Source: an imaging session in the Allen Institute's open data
# The largest inputs to one visual cortex neuron are not timed by the film the mouse watches

Several times a minute, while a mouse sat still in front of a film, glutamate arrived all over the dendrites of one neuron in its visual cortex. Synapses on separate branches, in planes 60 µm apart, became active together for about a twentieth of a second. These volleys were the largest inputs recorded, yet they fell at different moments each time the film was replayed. They almost vanished when the screen showed a noise pattern that the synapses followed better, and they stopped when the mouse ran. The synapses stayed active through all of this. What changed most clearly was how much of their input arrived at once.

Volleys came with larger rises of calcium in the cell body than smaller surges did. But they were rare, and most of the cell's large calcium transients, the usual sign of firing, came with much milder input. All of this comes from one cell in one mouse over 65 minutes.

## The cell and the experiment

A pyramidal neuron in the upper layers of primary visual cortex collects thousands of excitatory synapses, mostly on dendritic spines. Each releases glutamate when a spike in its axon succeeds in freeing a vesicle. Many of those axons come from nearby cortex, and others from the thalamus or distant areas. Watching glutamate on one dendritic tree therefore shows a sample of the surrounding circuit, as this cell receives it.

This neuron belonged to a 16-week-old wild-type male. Its cell body lay 137 µm deep, near the top of layer 2/3, and its spiny dendrites suggest a pyramidal cell. It carried a red calcium sensor and the green glutamate sensor iGluSnFR4f, which can report release at single synapses (Nature Methods, 2025, PMC12904790).

A two-photon microscope scanned two planes at about 150 and 119 frames per second. The upper plane, 77 µm deep, held 46 glutamate sites on dendrites that were probably apical. The lower held the cell body and 68 sites on branches that were probably basal. Each of these 114 sites is roughly one synapse. “Input” below means their combined glutamate signal, with every site counted equally. It includes some measurement noise and largely misses changes slower than a few seconds. It is not a measure of current, and it leaves out inhibition.

The mouse had no task and was free to run. It saw gratings drifting in eight directions, 20 times each. It also had five showings each of three clips from the film Touch of Evil, shuffled versions of those clips, and “zebra noise”, a five-minute movie of shifting black and white stripes. No pupil or eye measurements were available, so running is the only direct sign of arousal.

## Input arrives in brief volleys across the tree

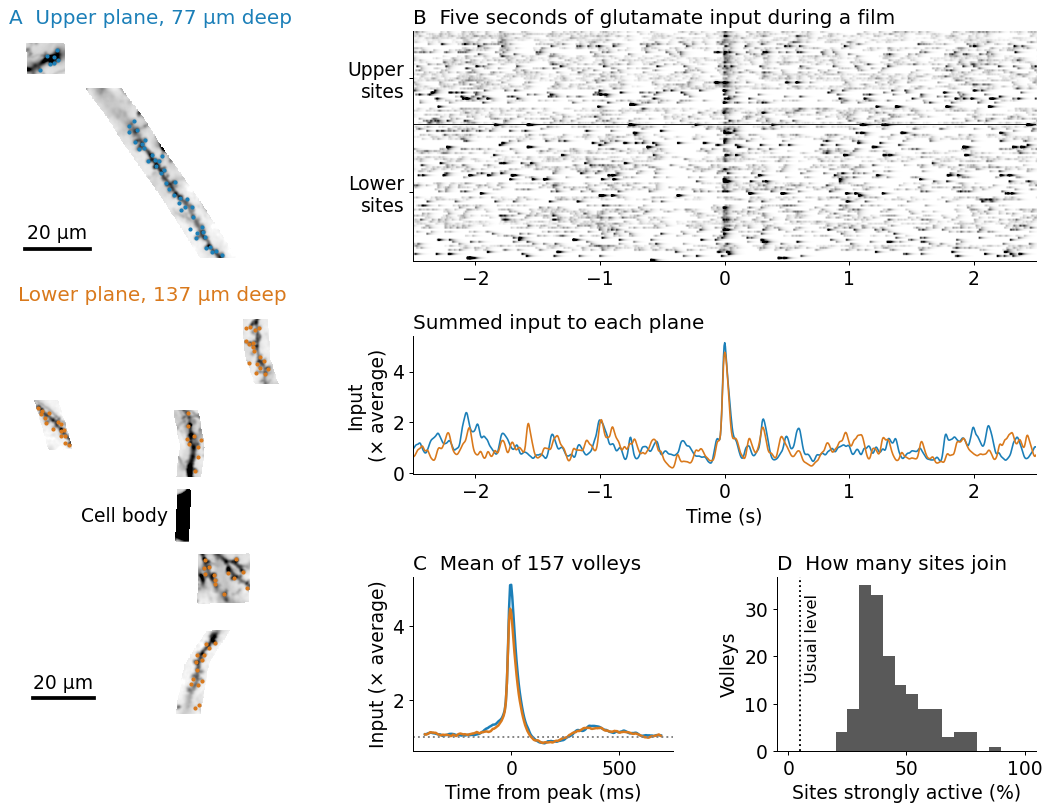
Most of the time the synapses acted nearly independently, and a typical pair had a correlation of only 0.03. Their activity was uneven: the median site delivered 22% of its signal in its busiest 5% of the time, and the sparsest tenth of sites delivered more than half.

Against that background, total input jumped to at least three times its average on 157 occasions, called volleys here. The same synapses shifted in time relative to one another never reached that level. The median volley peaked at 3.8 times the average and the largest at 10.4 times. Volleys are the extreme end of a continuous range of smaller surges.

Their form was regular. A volley lasted a median of 52 ms at half height, which includes the sensor's own decay. On average it reached the two planes within a few milliseconds of each other. Input then sank 14% below average at 125–200 ms and rebounded to 23% above it at about 400 ms.

In the median volley, 39% of sites were in the top 5% of their own activity, and in the broadest, 86% were. Each site had a characteristic share, rising between 1.4-fold and 6.6-fold, and kept it from early volleys to late ones (correlation 0.86). That share was unrelated to how well the site followed the screen. Volleys nonetheless accounted for only about 5% of a typical site's large events.

Movement is a poor explanation. The wheel was still, and the green fluorescence of the cell body changed by only 1–2% while the synaptic sites nearly doubled in brightness. When large peaks were picked from the upper plane alone, 96% coincided with unusually high input in the lower plane.

Electrical recordings in other animals show that cortical cells at rest receive occasional large, synchronous excitation. The volleys are probably those events seen synapse by synapse. The likely mechanism is a burst of recurrent excitation in the surrounding network, cut short by inhibition or synaptic depression, which would also explain the dip. Their source was not observed, and glutamate spilling from synapses on other cells may add to the largest ones.

## The screen affects how often volleys come, but films do not time them

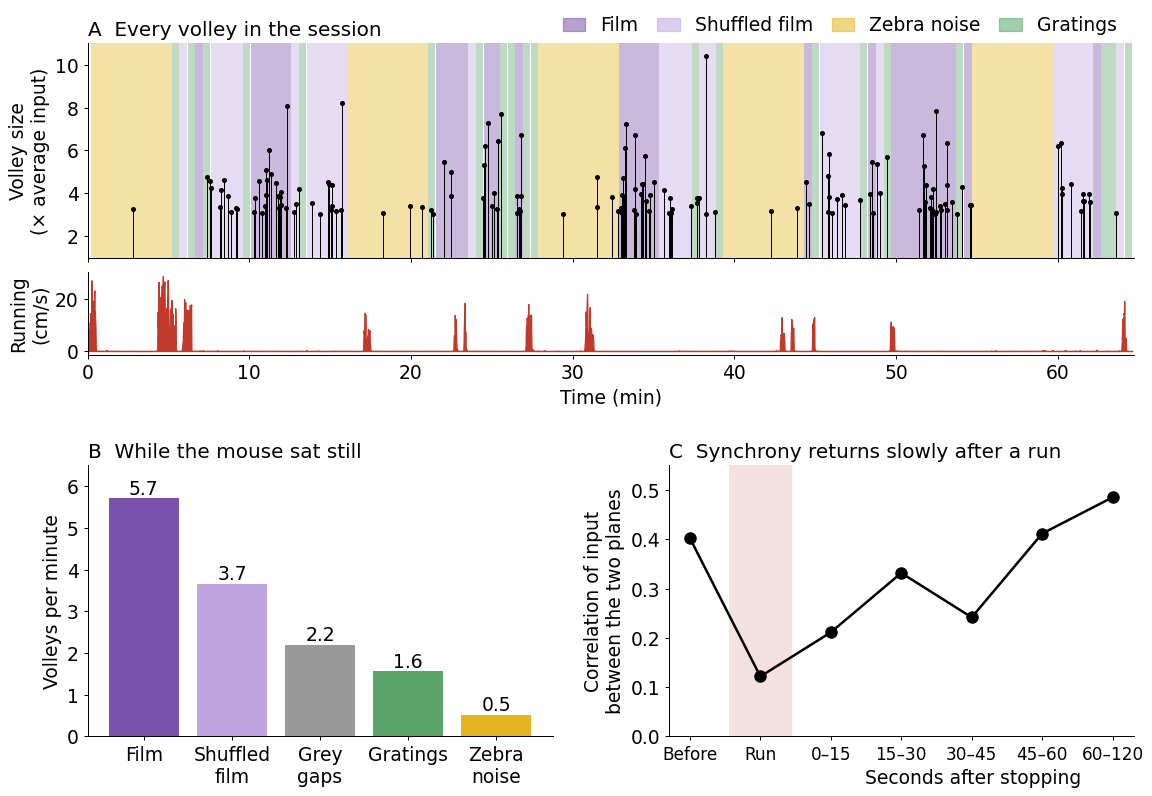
With the mouse still, volleys came 5.7 times a minute during intact films and 3.7 times during shuffled films. During zebra noise they came only 0.5 times a minute. Of the volleys above four times average, 51 occurred in 28 minutes of film of either kind, and just one in 21.5 minutes of zebra noise. The contrast was greatest for large events, since smaller surges to twice the average were still about half as frequent in noise as in films. Mean input, and the overall brightness of the sites, were the same in zebra noise and films to within about 2%.

The stimuli were interleaved through the hour, and all five showings of zebra noise had low rates, from 0 to 1.2 a minute. Slow drift cannot produce that pattern, and it held when the 90 seconds after each run were left out. On the three occasions when a film directly followed zebra noise, the first volley came within 6 to 19 seconds.

The films did not trigger volleys at particular scenes. Volleys in different showings of a clip fell within 150 ms of the same frame six times, where chance predicts 5.6. The gap between intact and shuffled films was too uncertain to interpret. An abrupt stimulus could occasionally set one off, however. Four of the seven volleys during gratings came 100–300 ms after the grating appeared, a window covering only a tenth of the time, and smaller surges clustered there too.

Other work has found that sensory stimulation can shift cortex from synchronous to asynchronous activity, and a model reproduces this by letting strong input block travelling waves (Journal of the Royal Society Interface, 2018, PMC5908533). That may apply here. On this reading, zebra noise kept the local circuit engaged, while the films drove it so weakly that it produced its own bursts.

One result does not fit neatly. If weak drive were all that mattered, the grey screen between gratings should have had the most volleys, yet it had 2.2 a minute, against 1.6 during the gratings, with only seven volleys behind each rate. Those gaps mostly lasted one second, perhaps too short for the resting state to return. Alternatively, the films may have let the mouse grow drowsy in a way that only the pupil would have shown.

## Running breaks up the synchrony, and the effect outlasts the run

The mouse ran in 13 bouts, covering 8% of the session, at about 10 cm/s. No volley occurred in the 191 seconds of running recorded in both planes, where the stimuli on screen predicted seven. The correlation between fast input fluctuations in the two planes fell from 0.43 at rest to 0.12. It fell under every stimulus, even zebra noise, where it was only 0.28 at rest.

The synapses remained active but largely stopped acting together. Single sites fluctuated about as much as before, and mean input stayed within about 2% of its usual level. The overall brightness of the sites rose by about 4%, however, so steady release may have increased.

Synchrony came back slowly. In the 45 seconds after runs there were four volleys where about 20 were expected, and the correlation between planes was 0.27. It regained its earlier level after roughly a minute, although volleys returned within 30 seconds after three of the bouts. Because the wheel had stopped, shaking of the image is unlikely to explain this aftermath. Synchrony was also already low, at 0.15, in the last five seconds before a run, though that rests on little data.

Single synapses changed in opposite directions. Nine sites reliably gained input during running, by up to 64%, and seven lost it, by up to 25%. About one site would pass that test by chance. Small shifts of focus could contribute to these individual changes. Responses to zebra noise were no more repeatable during and just after running than at rest, so the loss of synchrony brought no measurable gain in visual fidelity.

The timing suggests a change in arousal that begins before movement and outlasts it. Cholinergic axons in mouse cortex become active before walking, stay active during it and quieten slowly afterwards, in step with the pupil (Reimer and colleagues, 2016, PMC5105162). Acetylcholine is therefore a plausible cause, but it was not measured.

## Single synapses follow zebra noise far better than films

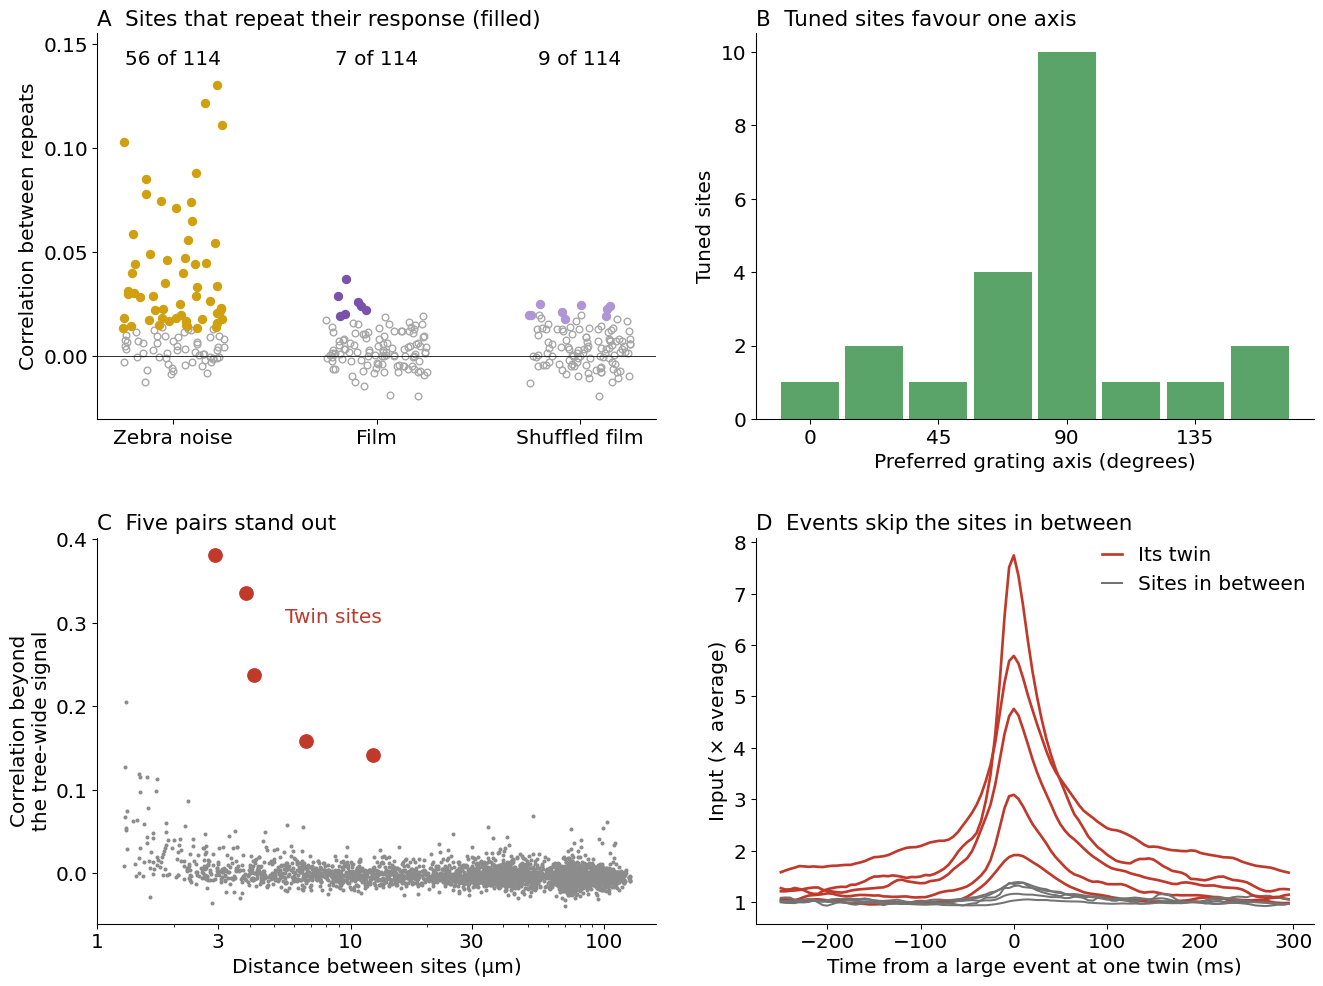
Zebra noise evoked a repeatable pattern at 56 of the 114 sites, with similar proportions in both planes. Intact films did so at seven sites and shuffled films at nine, where about one is expected by chance. The noise movie was longer, but a stretch as short as the films still gave 48 sites.

Even for zebra noise the repeatable part was small. The correlation between showings, measured in tenths of a second, averaged 0.022 and reached 0.13 at the best site. For films it averaged 0.004. A tenth of the sites carried about 40% of the repeatable response to noise. Measurement noise lowers all these values, so they understate how reliable the synapses are, but it cannot readily explain the fivefold difference between stimuli.

The films were not simply mistimed. Repeats of zebra noise lined up to within one movie frame throughout the hour, and sliding the film repeats against each other revealed no hidden match. Nor did the volleys mask a film response, since removing the shared signal left it unchanged. The faint response that existed tended to lie at the sites that followed zebra noise.

Unreliable vesicle release and variable presynaptic firing probably keep any one synapse noisy. Why the films did so poorly is less clear. They were drawn about 1.7 times as wide as the noise, and a reasonable guess is that they offered little contrast or motion in the patch of visual space these axons report, whereas zebra noise sweeps edges across the whole display. Drowsiness during films could also contribute. The result should not be read as a general indifference of visual cortex to natural scenes.

## Tuned inputs lean modestly towards one orientation

Gratings raised total input from about 75 ms after onset. On average it peaked 26% above the preceding grey level at 155 ms, far short of a volley, and settled at 7% above it, against about 4% when the screen simply stayed grey. Twenty-two sites distinguished between directions, and 15 of them preferred an orientation within 22.5° of the same axis, where an even spread would give five or six. Much of this lean was shared across the tree, and with the common response set aside only about 40% of tuned sites favoured that axis. Preferences were stable, differing by a median of 9° between the two halves of the session.

Together the sites identified which of eight directions was shown on 50% of held-out trials, against 12.5% by chance. Their plain sum was only weakly selective, rising by 6% for the worst direction and 17% for the best, which lay 45° from the favoured axis. Tuned sites within 10 µm of each other were no more alike in preference than distant ones, though there were only 16 such pairs.

Layer 2/3 cells with similar preferences are known to connect preferentially, which could produce this bias. A regional bias in the available axons, or in glutamate spilling from them, could too. The cell body gave no measurable orientation preference with which to decide.

## Five pairs of synapses behave as if they shared an axon

Once the tree-wide signal was set aside, neighbouring synapses had almost nothing in common. Among 704 pairs lying 2.5 to 15 µm apart, the median remaining correlation was zero. Five pairs stood out, with correlations of 0.14 to 0.38 at separations of 2.9 to 12.2 µm. None of the 5,647 more distant pairs exceeded about 0.1. Some pairs closer than 2.5 µm were also correlated, but they may share light.

These twins were active at the same instant, to within the 5 ms sampling step, and their coupling was equally strong in both halves of the session. In the three closest pairs, a large event at one site coincided with strong activity at its twin 70–80% of the time. For ordinary neighbours the figure was 11%. Large events raised the twin to between 1.9 and 7.7 times its average, while the sites lying between them reached at most 1.4 times. Spreading glutamate or blurred light should not skip those sites. The closest pair also contained two of the sites most strongly boosted by running, at 64% and 52%.

The simplest explanation is one axon making two contacts on the same branch, although the two weakest pairs could be separate axons that fire together. Electron microscopy has shown such double contacts, and connections made of two or more synapses occur between layer 2/3 pyramidal cells in this area (eLife, 2022, PMC9704804). Here they would involve 10 of the 114 sites, although weaker pairs could have been missed and no axon was traced. On these branches, strong local coordination was confined to a few specific partners.

## Volleys reach the cell body, but most of its transients follow modest surges

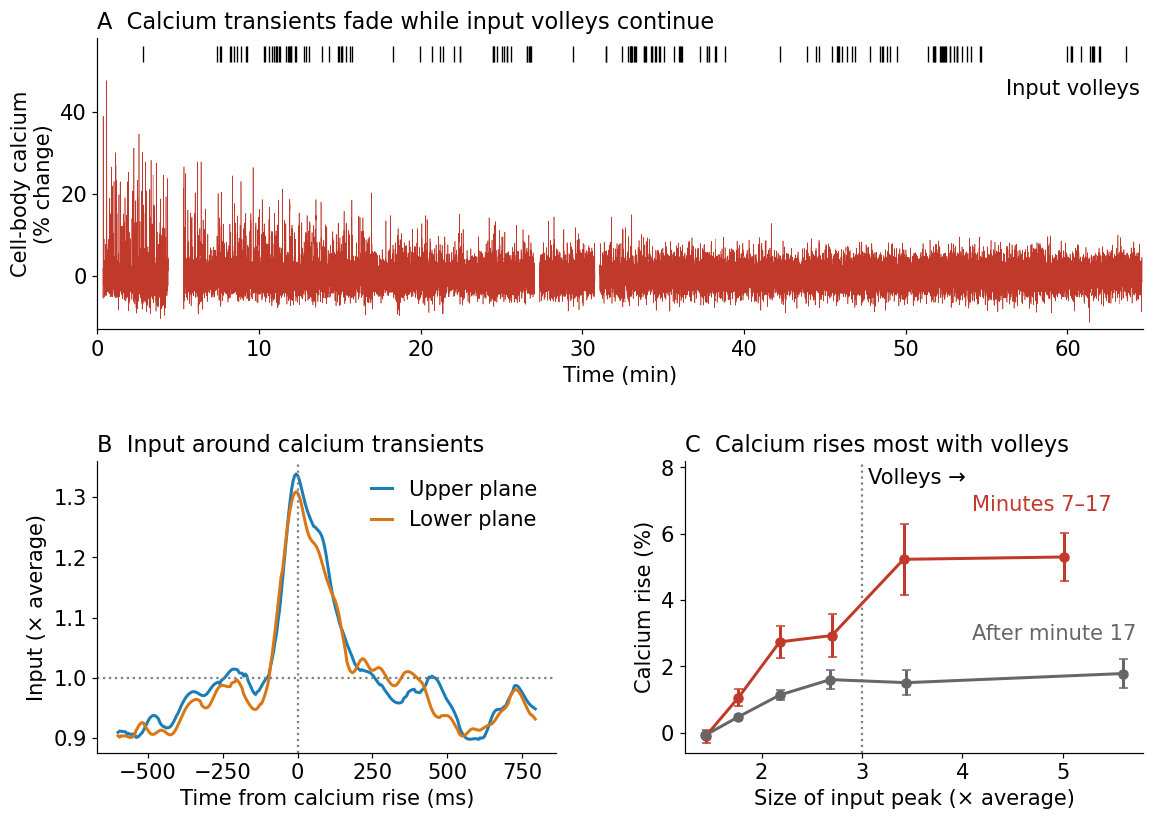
In the first 17 minutes the cell body produced 167 clear calcium transients, each a rise of more than 10%. They had a median size of about 15% and fell by half in about a fifth of a second. In the 100 ms before a transient, input was 17% above average, a level never reached with randomly shifted times. It peaked at 35% above average as calcium rose, with both planes contributing about equally.

This small sample of the cell's synapses predicted its calcium fairly well. Their plain sum correlated with it at 0.31, and weighting the sites individually raised this to 0.43 on held-out periods. Some synapses may belong to the assemblies that drive this cell, or some may simply have been measured more cleanly.

Volleys came with the largest average rise in calcium. Between minutes 7 and 17, input peaks of about 2.2 times average brought a rise of 2.7%, and the 41 volleys brought 5.3%. Seven of those volleys coincided with a clear transient, where chance predicts two or three. Calcium often began to climb in the 150 ms before the volley's peak, while input was still building. Yet volleys were so rare that they accompanied only seven of the 167 transients. The effect also seemed to level off, since peaks of five times average did no more than peaks of 3.4 times, though each group held only about 20 events.

In awake mouse visual cortex, inhibition follows population activity as closely as excitation does (Neuron, 2016, PMC4826437). The largest volleys may recruit matching inhibition that caps the cell's response. A volley may also be too brief to sustain a burst of spikes. Both are guesses, and these volleys came while the calcium signal was already weakening.

## The output signal fades while the input carries on

The cell body produced 70 clear transients during the first showing of zebra noise, then 15, nine, one and none during the other four. The transients shrank gradually into the noise. Only 33 came after minute 17, still accompanied by surges of input, and the last came near minute 42. The synapses showed no such decline. They still repeated their responses, and volleys of the same size kept arriving. After minute 17 those volleys came with a calcium rise of only 1.6%.

Simple dimming does not account for this, because resting red fluorescence had fallen only 14% by the second showing. The sensor may have lost its responsiveness under the laser, or prolonged illumination may have altered the cell. The neuron may also really have fired fewer bursts as the mouse settled, although later runs did not bring them back. A technical cause is the safer assumption, and the fading is not evidence of habituation.

The link from input to firing therefore rests mainly on the first quarter of the session. The findings about the input itself span the whole hour. They show a neuron in which a minority of synapses carry most of the repeatable visual signal, and in which both the stimulus and the animal's state govern whether the synapses act together.

